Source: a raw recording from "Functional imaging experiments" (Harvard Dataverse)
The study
Two-photon imaging of one mushroom body output neuron type per fly (MBON03, MBON04 or MBON22) in 27 tethered Drosophila, with behaviour filmed. Each fly has five 5-min trials: alone (control), before, during, 1 h after and 2 h after a second fly enters the arena.

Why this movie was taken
It is trial 5 of one fly, inferred from its label to be group-housed; the second fly entered 2 h earlier and is still present. The head-fixed adult female is on an air-supported ball. MBON03 (MBON-beta'2mp) neurites express GCaMP6s and tdTomato. Three panels show one field: top, green, GCaMP6s (calcium); middle, GCaMP6s dF/F, black (0 or less) through purple and orange to pale yellow (1.5 or more), F0 being each pixel's 20th percentile in this movie; bottom, magenta, tdTomato (structure, calcium-insensitive). Single plane, 0.311 µm/pixel, orientation unknown; 300 frames 1.00 s apart, each averaging 8 raw frames, aligned and smoothed; edges filled by reflection. Contrast is set per movie. No timed stimulus; walking and encounters are not shown. Drift, deformation and bleaching are uncorrected, so changes shared with tdTomato may not be calcium. The authors excluded the first minute because of possible scan-onset effects.

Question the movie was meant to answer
Does GCaMP6s signal in these neurites vary over the trial, when and where, and is any change independent of tdTomato?

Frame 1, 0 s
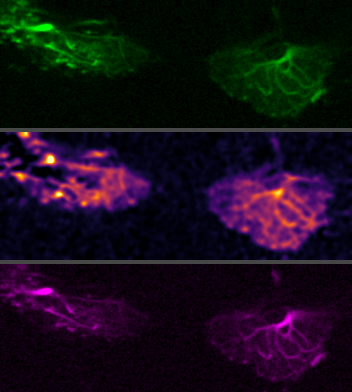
MBON03 is a mushroom body output neuron. In other work, its dendrites in the β′2m and β′2p compartments collect cholinergic input from α′/β′ Kenyon cells, dopaminergic neurons adjust those synapses, and its glutamatergic axon carries the result to protocerebral areas that shape approach and avoidance. The plane cuts two separate arbors: a fan whose thick trunk divides into curved branches amid fine neurites, and an elongated arbor, coarser and more punctate at one end. They may be the two hemispheres' β′2 arbors, but this plane cannot establish that or separate dendrite from axon. The experiment asks whether calcium here varies two hours into living beside another fly.

The neurites start above their own baseline: dF/F is moderately raised across both arbors, including the fine neuropil, so calcium may be elevated throughout. This is no proof of a social response, since F0 comes from this same movie and the first minute may carry scan-onset effects or later bleaching. The hottest spots are less trustworthy: near the trunk the peak sits beside the brightest tdTomato, and in the coarse region peaks abut zero-value patches, as displaced processes would produce. The diffuse elevation must outlast such shifts, and differ from tdTomato, to count as calcium.

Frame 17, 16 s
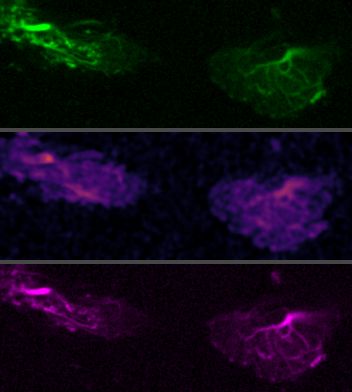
GCaMP6s signal in MBON03 falls over this interval, and it falls in both arbors together. The diffuse dF/F rises slightly to about 3 s, is clearly lower by 8 s, and continues down to a weak, even level at 16 s. From 3 to 16 s GCaMP6s drops by about a third in the fan's fine neurites and slightly more in the finer end of the other arbor, while their tdTomato drops by about 12% and 18%. Part of the fall is therefore shared, from bleaching or focus, but most of it is not. GCaMP6s in other neurons clears within a few seconds, so a decline this long would suggest that the neuron's drive is relaxing. The likeliest reason is scan onset: this fly's other recordings, including the one made alone, also start high in the fan and decline, mostly within the first half minute. Whether the laser excites the neuron or only alters the indicator cannot be told, and a social cause is not needed.

The tissue also moves. In the coarse arbor the tdTomato-bright process shifts and other branches enter the plane, while zero-value patches fill by 8 s, partly return at 11 s, then fade. This supports displacement as the source of those hotspots, and the remaining trunk peaks deserve the same caution.

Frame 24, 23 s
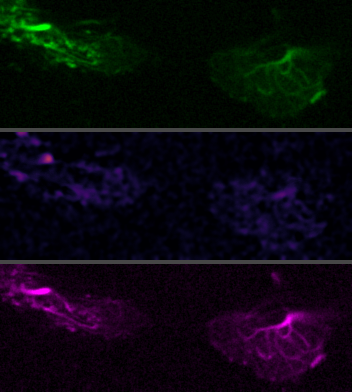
Calcium in MBON03 probably keeps falling, in both arbors and mostly after 18 s, until the diffuse dF/F lies only slightly above baseline at 23 s. The fan gives the cleanest evidence: GCaMP6s dims in its fine neurites and the trunk peak fades, while the tdTomato branches hold their shape and brightness. Neither defocus nor shared laser changes would readily do that. Because F0 is the 20th percentile, a steady bleach would approach it only late in the movie, so reaching it this early favours a drop in activity or scan-onset settling. Loss of a drive common to both arbors would fit, but the source is a guess and no encounter is shown.

The coarse arbor is less reliable. Zero-value patches open along its processes by 20 s and refill by 23 s, while the spot at the end of its tdTomato-bright process sharpens and then weakens. That paired gain and loss suggests brief tissue displacement, not local inhibition and excitation.

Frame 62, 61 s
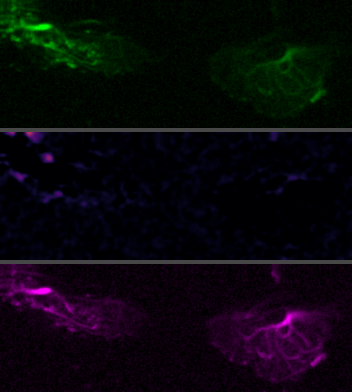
MBON03 probably has a distinct calcium event at 31–35 s, then falls to a low by 61 s. After a weak level at 23–30 s, the fan's diffuse dF/F more than doubles within one second at 31 s, stays high at 32 s and fades to near baseline by 36 s, with the finer end of the other arbor rising and falling alongside it. The tissue shifts at the onset and the fan's tdTomato brightens too, but by about 9% against 29% for GCaMP6s. At 33 and 41 s the tissue sits in similar positions, yet the signal is present only at 33 s. A sharp rise and a fall over a few seconds fit a short volley of shared input clearing from the indicator, and bleaching or slow scan-onset settling cannot produce such a rise. A weaker, broad return at about 49–58 s is followed by most fine neurites reaching or dropping below F0 at 60–61 s, which suggests weak input then.

The coarse arbor gives no clear local event. Its raised band comes and goes several times between 26 and 53 s with the same tdTomato pattern of processes, and the strong peaks at 55 s, beside zero-value patches or at the filled edge, accompany another tdTomato shift. Displacement is likelier than local excitation.

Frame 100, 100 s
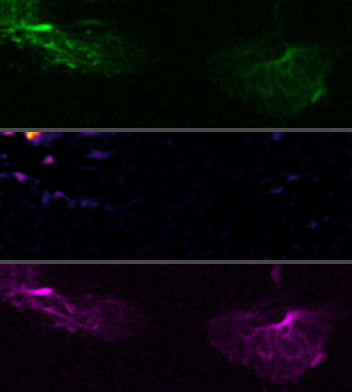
MBON03 probably has another brief burst of activity here, smaller than the one at 31 s but cleaner. The fan's diffuse dF/F starts to rise at 65 s, peaks at 67–68 s and is almost gone by 74 s, with a weaker rise in the other arbor. From 61 to 67 s GCaMP6s in the fan's fine neurites gains about 45% while their tdTomato changes by about 1%, so neither movement nor a shared laser change readily explains it, and bleaching cannot. The tissue takes up similar positions at 55, 66 and 73 s, yet the signal is high only at 66 s. Its spread across the fan suggests broad depolarisation rather than input to one branch, perhaps from a volley of Kenyon-cell input shared by both arbors. It comes after the first minute, so scan onset is not needed for the arbors to change together. Its trigger is unknown.

The fan then stays at or below F0 from about 75 to 100 s, a long quiet spell. The coarse arbor's band at about 71, 79 and 87–89 s is different: tdTomato processes sharpen with it each time while the fan stays low, so tissue displacement is likelier. At 100 s the fan is slightly blurred in both channels, and the strong peak at the filled edge is not reliable calcium.

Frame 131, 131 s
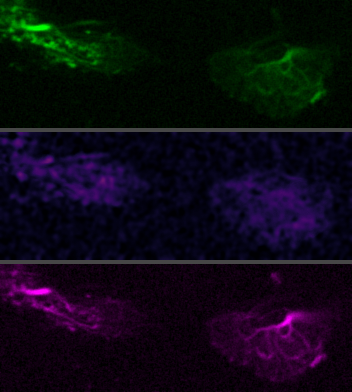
MBON03 goes through its quietest stretch so far and then switches on abruptly at about 123 s, in the fan first. GCaMP6s in the fan's fine neurites sinks further below F0 to a low at about 105–111 s, although tdTomato changes little, and partly recovers by 119 s; bleaching would not reverse. Between 122 and 123 s GCaMP6s jumps by over a quarter through the fan while tdTomato rises only a few per cent. The tissue shifts at that moment, but it sits in similar positions at 121 and 125 s, and only at 125 s is the fan filled. Such a sharp onset suggests that a drive is switched on, synaptic or modulatory, rather than slowly accumulated; its trigger is unknown.

The other arbor's fine end is still silent at 123 s, begins to rise from 124 s and catches up by 131 s, so the drive seems to reach the arbors unequally. The fan dips at 126–127 s and strengthens again by 131 s. Empty background rises faintly at 130–131 s in both channels, so stray light may add a little there.

The coarse arbor's band at about 110 and 115–121 s follows sharpened tdTomato processes while the fan stays silent, so displacement is likelier. The loss of the 100 s edge peak by about 103 s fits this too.

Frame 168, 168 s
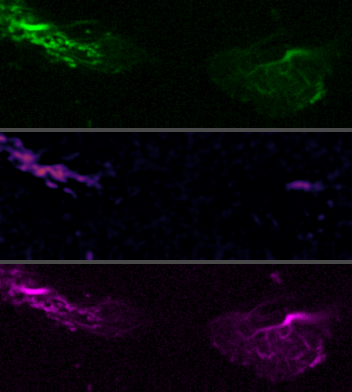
MBON03 probably sustains raised calcium until about 166 s, more than 40 s after the onset near 123 s and its longest active period so far, then falls silent in both arbors. The finer end of the coarse arbor strengthens by 137 s; the fan is weak until 143 s, climbs to peaks at about 149 and 154 s, and drops back by 156 s to a moderate level. Its tdTomato changes by only a few per cent at those peaks. The other arbor stays high for longer, so local differences seem to sit on top of a shared drive, though movement may contribute. Fluctuating Kenyon-cell input or dopaminergic modulation tied to behavioural state could sustain such activity, but that is a guess.

The tissue shifts at 158–162 s: the fan's trunk looks longer and the coarse processes sharpen in tdTomato, explaining their local peaks. Yet tdTomato looks much the same at 162 and 168 s while the diffuse signal disappears, most of it between 165 and 168 s. A loss in about three seconds fits calcium clearing once activity stops. The hotspots at the end of the bright process and near the filled edge are better explained by displacement.

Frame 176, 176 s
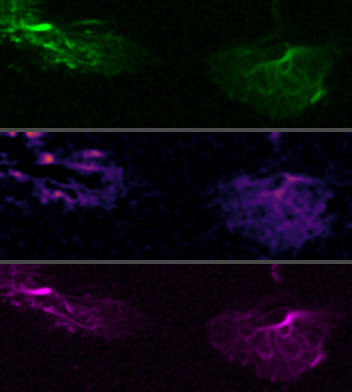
MBON03 probably becomes active again almost at once, so the silence at 168 s was a short gap rather than a lasting stop. Diffuse dF/F reappears faintly by 169 s, is clear in the fan by 171–172 s, and then holds to 176 s, with the fine end of the other arbor rising alongside it. The tissue provides a useful control: at 173 s it returns close to its 168 s position, with similar tdTomato branches in the fan and the same coarse processes, yet the fan's fine neurites are now raised where they had been silent. Calcium entry explains that better than movement. The rise over a few seconds and its spread through both arbors fit renewed common drive, perhaps fluctuating Kenyon-cell input, though its source is unknown.

The coarse arbor's bright band fades by 171 s and returns at 173 s with that same tissue position, so it mainly reports displacement. At 176 s zero-value patches open beside hotspots as the tdTomato processes shift, and the fan's trunk ridge also accompanies a changed trunk shape; neither indicates local inhibition or excitation.

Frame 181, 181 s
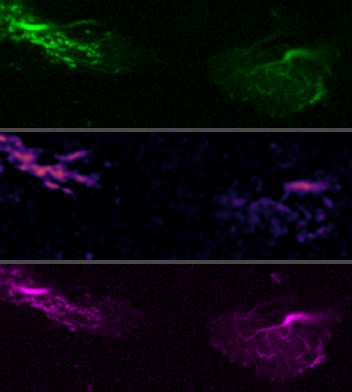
MBON03 is probably winding down from its second active bout here, about ten seconds after it began. Diffuse dF/F peaks through the fan's fine neurites at 177–178 s, starts to fall at 179 s, and by 181 s only faint patches remain. The tissue shifts at about 179 s, which may contribute to the first drop. From 179 to 181 s, however, the tdTomato branches look much the same while the fine-neurite signal keeps fading, so calcium clearing as the drive wanes explains this better than movement. A decline over a few seconds is compatible with GCaMP6s decay. The fine end of the other arbor, weakly raised at 177–178 s, also fades, but its tdTomato dims by about a tenth too, so loss of a shared input is only part of the likely explanation.

The strong band in the coarse arbor appears with sharpened tdTomato processes and holds while the fan fades. The trunk ridge likewise persists as the trunk lengthens in tdTomato. Both probably report displacement, and the 176 s zero-value patches, gone within a second, fit that reading too.

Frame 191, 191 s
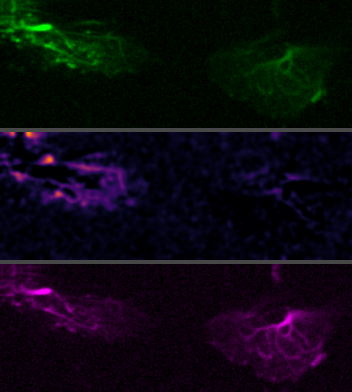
MBON03's two arbors part company here: the fan's bout runs out while the finer end of the other arbor becomes more active. Diffuse dF/F in the fan is weak at 181–183 s, fainter at 184 s and nearly gone by 186 s. The slight gain at 183 s accompanies a tissue shift and is no larger than frame-to-frame variation, so it is not a secure separate event. The other arbor's fine end rises from near silence at 181 s to a clear, even signal by 187–191 s. The tissue gives a good control: at 183 and 191 s both arbors lie in similar positions, yet GCaMP6s relative to tdTomato falls by about a fifth in the fan and rises by about a sixth in the other arbor's fine end. A single focus change would not readily do that. If the arbors belong to different hemispheres, each MBON03 may receive its own Kenyon-cell or modulatory drive; slower local clearance would not explain the rise.

The faint return in the fan at 188–189 s is shared by empty background, so it is not a secure event. The hotspots beside zero-value patches at 188 and 191 s still point to displacement, and the fan's trunk ridge vanishes as the trunk shortens into a fork, supporting movement as its source.

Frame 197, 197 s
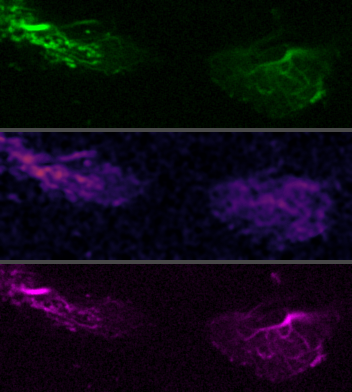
MBON03 probably enters another active bout, which builds over about five seconds and is strongest in the fan at 197 s. The fan's fine neurites are near baseline at 192 s, faintly raised at 193 s and clearly active by 194 s; dF/F then spreads across nearly the whole fan. Its tdTomato does not brighten between 192 and 194 s, and empty background does not rise with the fan then. At 197 s the tissue also lies much as it did at 168 s, when the fan was silent, so calcium entry explains the rise better than movement. The gradual, fan-wide rise suggests accumulating drive, perhaps repeated Kenyon-cell volleys, rather than one brief input.

The other arbor is already diffusely raised at 192–193 s, before the fan, continuing the activity it built up over the previous ten seconds. That strengthens the case for local differences in input, though tissue movement still weakens it. The 191 s hotspots and zero-value patches largely vanish by 193 s, supporting displacement. The fan's trunk ridge at 196 s and the coarse-end peaks at 197 s accompany changed tdTomato processes, so neither securely marks local excitation.

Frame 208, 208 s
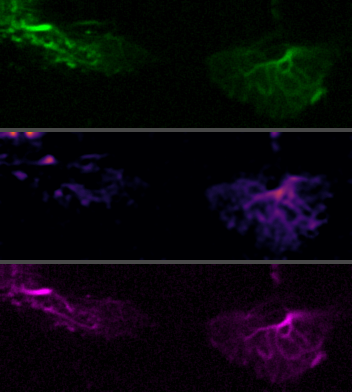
MBON03 probably sustains this bout for more than ten seconds and begins to wind down only after 207 s, in both arbors together. Diffuse dF/F fills the fan through 201 s, becomes patchier at 203–205 s, is even again at 206 s, then weakens by 208 s. The patchy phase accompanies a tissue shift, and GCaMP6s relative to tdTomato stays high throughout, so it is not a pause in firing. Empty background is raised at 198–199 s in both channels, which may inflate that peak, but the fan stays active at 206 s when the background is at zero. Continued synaptic drive would explain this better than one brief volley.

In the other arbor, the strong peaks at 203–204 s follow sharpened tdTomato processes while its fine end darkens. That end loses about 14% of its tdTomato at the same time and recovers in both channels by 206 s, so tissue displacement explains most of the apparent loss. From 207 to 208 s its signal falls alongside the fan's while tdTomato holds, suggesting calcium clearing as a shared drive wanes. The fan's remaining trunk peak follows the reshaped fork and is less secure.

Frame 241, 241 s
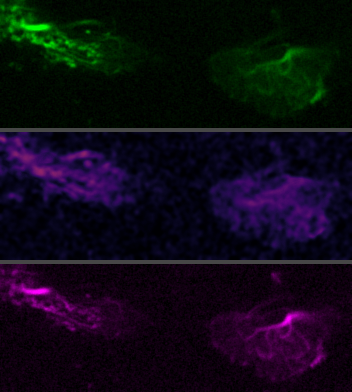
MBON03 probably ends its bout by 213 s, when dF/F is nearly gone from both arbors, then becomes active again over the next 20 s or more. Diffuse signal returns to the fan's fine neurites at 219 s, persists at 225–230 s and is strongest at 235 s. At 213 and 235 s the tdTomato branches look much alike, so calcium entry explains the difference better than movement, and bleaching cannot produce a late rise. Empty background is faintly raised at both times, so stray light alone is unlikely. The slow build suggests recurring or gradually strengthening common drive, synaptic or modulatory, of unknown source.

The other arbor probably joins in: its fine end is silent at 213 s but active at 235 s, despite similar hotspots and zero-value patches that suggest the same tissue position. By 241 s those patches fill and dF/F rises along the whole arbor while the fan stays active. Its tdTomato processes shift too, so displacement probably adds to the coarse band, but the broad rise may include calcium.

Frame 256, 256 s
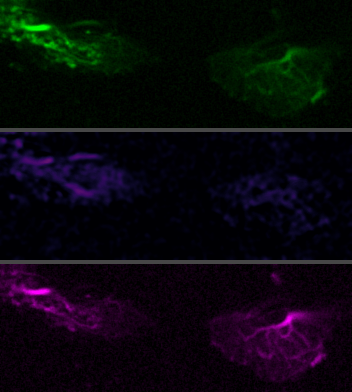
MBON03 probably holds this bout until about 255 s in the fan, with dips on the way, and then lets it lapse. Diffuse dF/F in the fan's fine neurites is strong at 241–243 s, dips at 245 s, recovers at 247 s, weakens at 249–250 s, recovers by 252–253 s and is only slightly above baseline at 256 s. The 245 s dip is shared by empty background and tdTomato, so it is not securely neural. The later dip and recovery have little tdTomato counterpart and suggest uneven drive, perhaps fluctuating Kenyon-cell input. The fall at 256 s accompanies a small tissue shift and slight tdTomato dimming, so its size is less certain, but GCaMP6s drops further than tdTomato and calcium clearing probably contributes.

The other arbor shifts between recurring positions: its coarse band at 241 s returns at 249 s, and its hotspots with zero-value patches at 246 s return at 251 s. That ties both patterns to displacement. Its fine end looks weaker at 249 than at 241 s, but its tdTomato dims as much, so calcium there probably stays raised while the fan dips. By 256 s it is fading too, though it stays above the fan, so any shared drive is probably weighted differently in each arbor.

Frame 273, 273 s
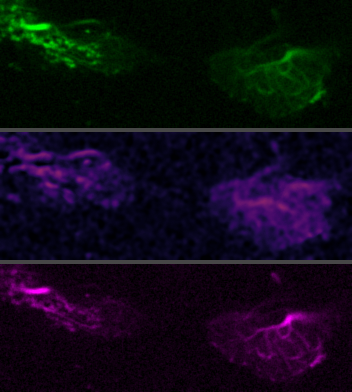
MBON03 probably falls silent and then becomes strongly active again, most clearly in the fan. The lapse at 256 s was not final: dF/F partly returns at 259 s, is gone from the fan's fine neurites at 261–265 s, fills them at 266–267 s, eases slightly and is strong and nearly fan-wide at 273 s. The best control is the tissue at 260–261 and 268–269 s, when both arbors lie in closely similar positions: the fan is nearly silent in the first pair of seconds and filled in the second. Calcium entry explains that better than movement, and an onset within about two seconds suggests a drive switched on, Kenyon-cell or modulatory, of unknown source. Background is faintly raised at 273 s, but far less than the fan. A strong rise this late also argues against bleaching as the main trend.

The other arbor's fine end looks nearly quiet at 268–270 s while the fan stays active, but its tdTomato is also dim then, so only part of that contrast can be neural. It joins the fan by 273 s. Its coarse peaks at 259 and 267 s and zero-value patches at 265 s accompany tdTomato shifts, so displacement is likelier there. A thin process leaving the fan also rises at 273 s, perhaps through calcium or a small focus change.

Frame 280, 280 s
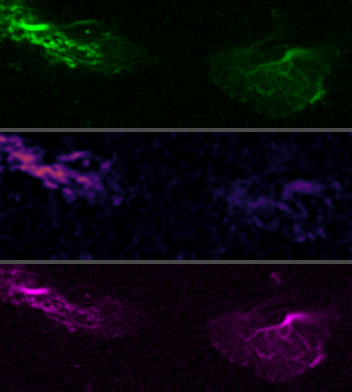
MBON03 probably winds down from its strong bout here, with most of the fan's fine neurites close to baseline by 280 s. Diffuse dF/F is uneven at 274 s, full at 275–276 s, clearly weaker by 277–278 s, slightly recovered at 279 s and then drops. The tissue shifts at 277 s, so the first step down is less secure. The overall fall is firmer: at 275 and 280 s the tdTomato fork and branches look alike and the coarse arbor shows the same strong band, suggesting the same position, yet only at 275 s is the fan filled. Calcium clearing as drive wanes explains that better than movement.

The coarse band weakens with the 276–277 s shift and returns as the fan quiets, so displacement probably dominates it. That arbor's fine end also looks weaker by 280 s, but its tdTomato dims nearly as much, so its calcium probably falls less than the fan's. Any shared drive again seems unevenly weighted. The thin process leaving the fan fades alongside it, modestly favouring calcium over focus. The remaining trunk ridge is less secure.

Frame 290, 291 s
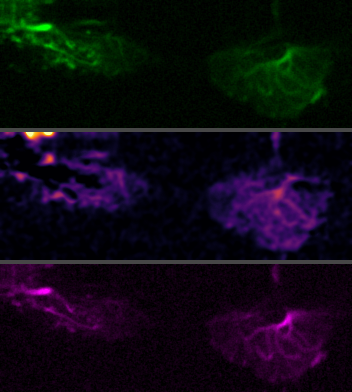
MBON03 probably falls silent again and then starts another bout, in both arbors at much the same time. The fan's fine neurites stay only faintly raised at 283–284 s and drop to or near F0 at 286–287 s. Diffuse dF/F returns by 288 s, eases slightly at 289 s and is strong and fan-wide at 290–291 s. From 286 to 288 s the tdTomato fork and branches barely change, one of the closest matches in the recording, so calcium entry explains the first rise better than movement. Renewed common drive, perhaps Kenyon-cell input, could produce it; its source remains unknown.

The other arbor's fine end still looks almost silent at 288 s, but its tdTomato is then at its dimmest, so much of it has probably left the plane. Relative to tdTomato its GCaMP6s rises with the fan's, and both are clearly active by 290–291 s. A fan lead is therefore not shown. A tissue shift by 291 s may inflate both signals, and it explains the edge hotspots and zero-value patches among the coarse processes. The thin process leaving the fan also changes shape in tdTomato as its dF/F rises, weakening the earlier case for calcium there.

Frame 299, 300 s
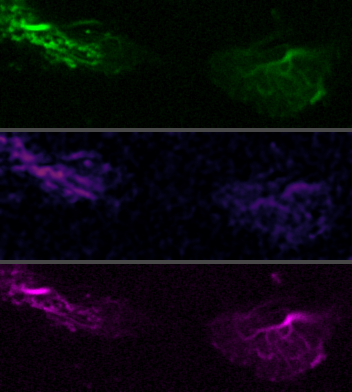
MBON03 probably sustains this bout until about 297 s and is winding down as the recording ends. Diffuse dF/F fills the fan through 296 s, apart from a weaker, patchier phase at 293–294 s, weakens by 298 s and is only faintly raised at 300 s. The tissue returns to similar positions at 291 and 297 s and at 294 and 300 s, and the fan is dimmer at each later time while its tdTomato branches look alike. Calcium clearing as drive wanes explains that better than movement. The other arbor's fine end weakens from 291 to 297 s but changes little, relative to tdTomato, from 294 to 300 s, so loss of a shared input is less secure there. Its edge hotspots, zero-value patches and coarse band recur with position, which supports displacement.

Over the trial, MBON03 calcium appears to vary in repeated bouts of seconds to tens of seconds, most securely in the fan and largely independent of tdTomato. Whether walking, internal state or the second fly drives them cannot be told here.

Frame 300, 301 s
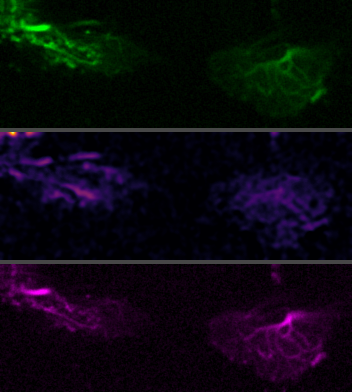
MBON03 shows no secure calcium change in this last second, so the recording stops with the fan still weakly active and the end of its final bout unseen. Diffuse dF/F in the fan's fine neurites stays low and is slightly higher around the central branches, but the tdTomato branches beneath the trunk also sharpen into clearer loops. A small tissue shift could therefore explain the gain, and a brief renewed input is possible but not shown. The decline described at 300 s simply does not continue in this frame.

The other arbor is rearranged rather than clearly excited. Its broad coarse band breaks into separate ridges as the tdTomato processes shift, while its finer end is slightly raised. A change that sharp within one second, matched by structure, favours displacement over local calcium entry or clearance. The new peaks at the filled edge have tdTomato counterparts and are not reliable calcium.

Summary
MBON03 is known to pool Kenyon-cell input in the β′2 compartments, where dopaminergic neurons adjust synaptic strength, and to pass the result to areas shaping approach and avoidance. GCaMP6s is highest at the start and declines in both arbors to about 23 s, most likely a scan-onset effect. Brief events follow at 31–35 s and, smaller, at 65–73 s, with a weak rise between them at about 49–58 s. The neuron then falls to its quietest stretch, lowest at about 105–111 s, and switches on abruptly at 123 s. From then on it is mostly active, in bouts at about 123–166 s, 169–185 s, 193–210 s, 218–255 s (with dips), 266–279 s and 288–298 s, with weak signal remaining at 301 s. Most fill the fan's fine neurites rather than single branches, suggesting arbor-wide drive, perhaps Kenyon-cell volleys or modulatory input, though the source is unseen. The other arbor often joins, unevenly and less securely. Tissue repeatedly shifts between similar positions, which probably explains most hotspots, zero-value patches and coarse bands.

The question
Partly answered. GCaMP6s signal varies, most securely in the fan's fine neurites, and largely independently of tdTomato: after the first minute, the main tdTomato shape changes account for only about a quarter of the variation in the fan's GCaMP6s-to-tdTomato ratio. In the fan, that ratio is about 40% higher after 123 s than between 60 and 123 s, which bleaching cannot produce. Moments with the tissue in similar positions but different calcium are the best evidence: 121 against 125 s, 168 against 173 s, 261 against 268 s, and 275 against 280 s. The opening decline is not a social signal on present evidence, since this fly's other recordings, including the one alone, also start high in the fan and decline. Changes in the coarse arbor mostly follow structure, and small focus changes remain possible everywhere. Bouts also occur in this fly's recording alone, so the second fly is not required for them. Without behaviour, the movie cannot say whether it alters them.

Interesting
1. A long quiet stretch ends within about a second at 123 s, and activity then stays high. A change in behavioural state could do this: in other work, several mushroom body dopaminergic types track bouts of walking [PMC10168698]. The recording with the second fly just admitted also has a quiet stretch in the fan that ends sharply. I am confident of the step, not its cause. The fan varies more in these two recordings than in the other three, but this is one fly and the planes differ. Aligning tdTomato-corrected traces with ball motion and fly distance, across flies, would test it.

2. The arbors vary almost together between about 36 and 122 s (correlation about 0.8) and much more loosely afterwards (about 0.4), with no consistent leader. The clearest split is at 181–193 s, when the fan falls silent while the other arbor's fine end rises. If they are opposite hemispheres, this could mean lateralised input; they may instead be different compartments or neurites, and focus affects the other arbor more. Confidence is moderate for the split, low for its meaning. Volumetric imaging with tracing would tell.

3. Tissue returns to similar positions, and some shifts accompany calcium changes (31, 123, 277 s). Walking, feeding movements or muscle contraction might move the brain and also engage MBON03, or movement might only mimic calcium. I am confident of the recurrence, not the link. Position-matched comparison against behaviour, plus a calcium-insensitive green control, would separate these.

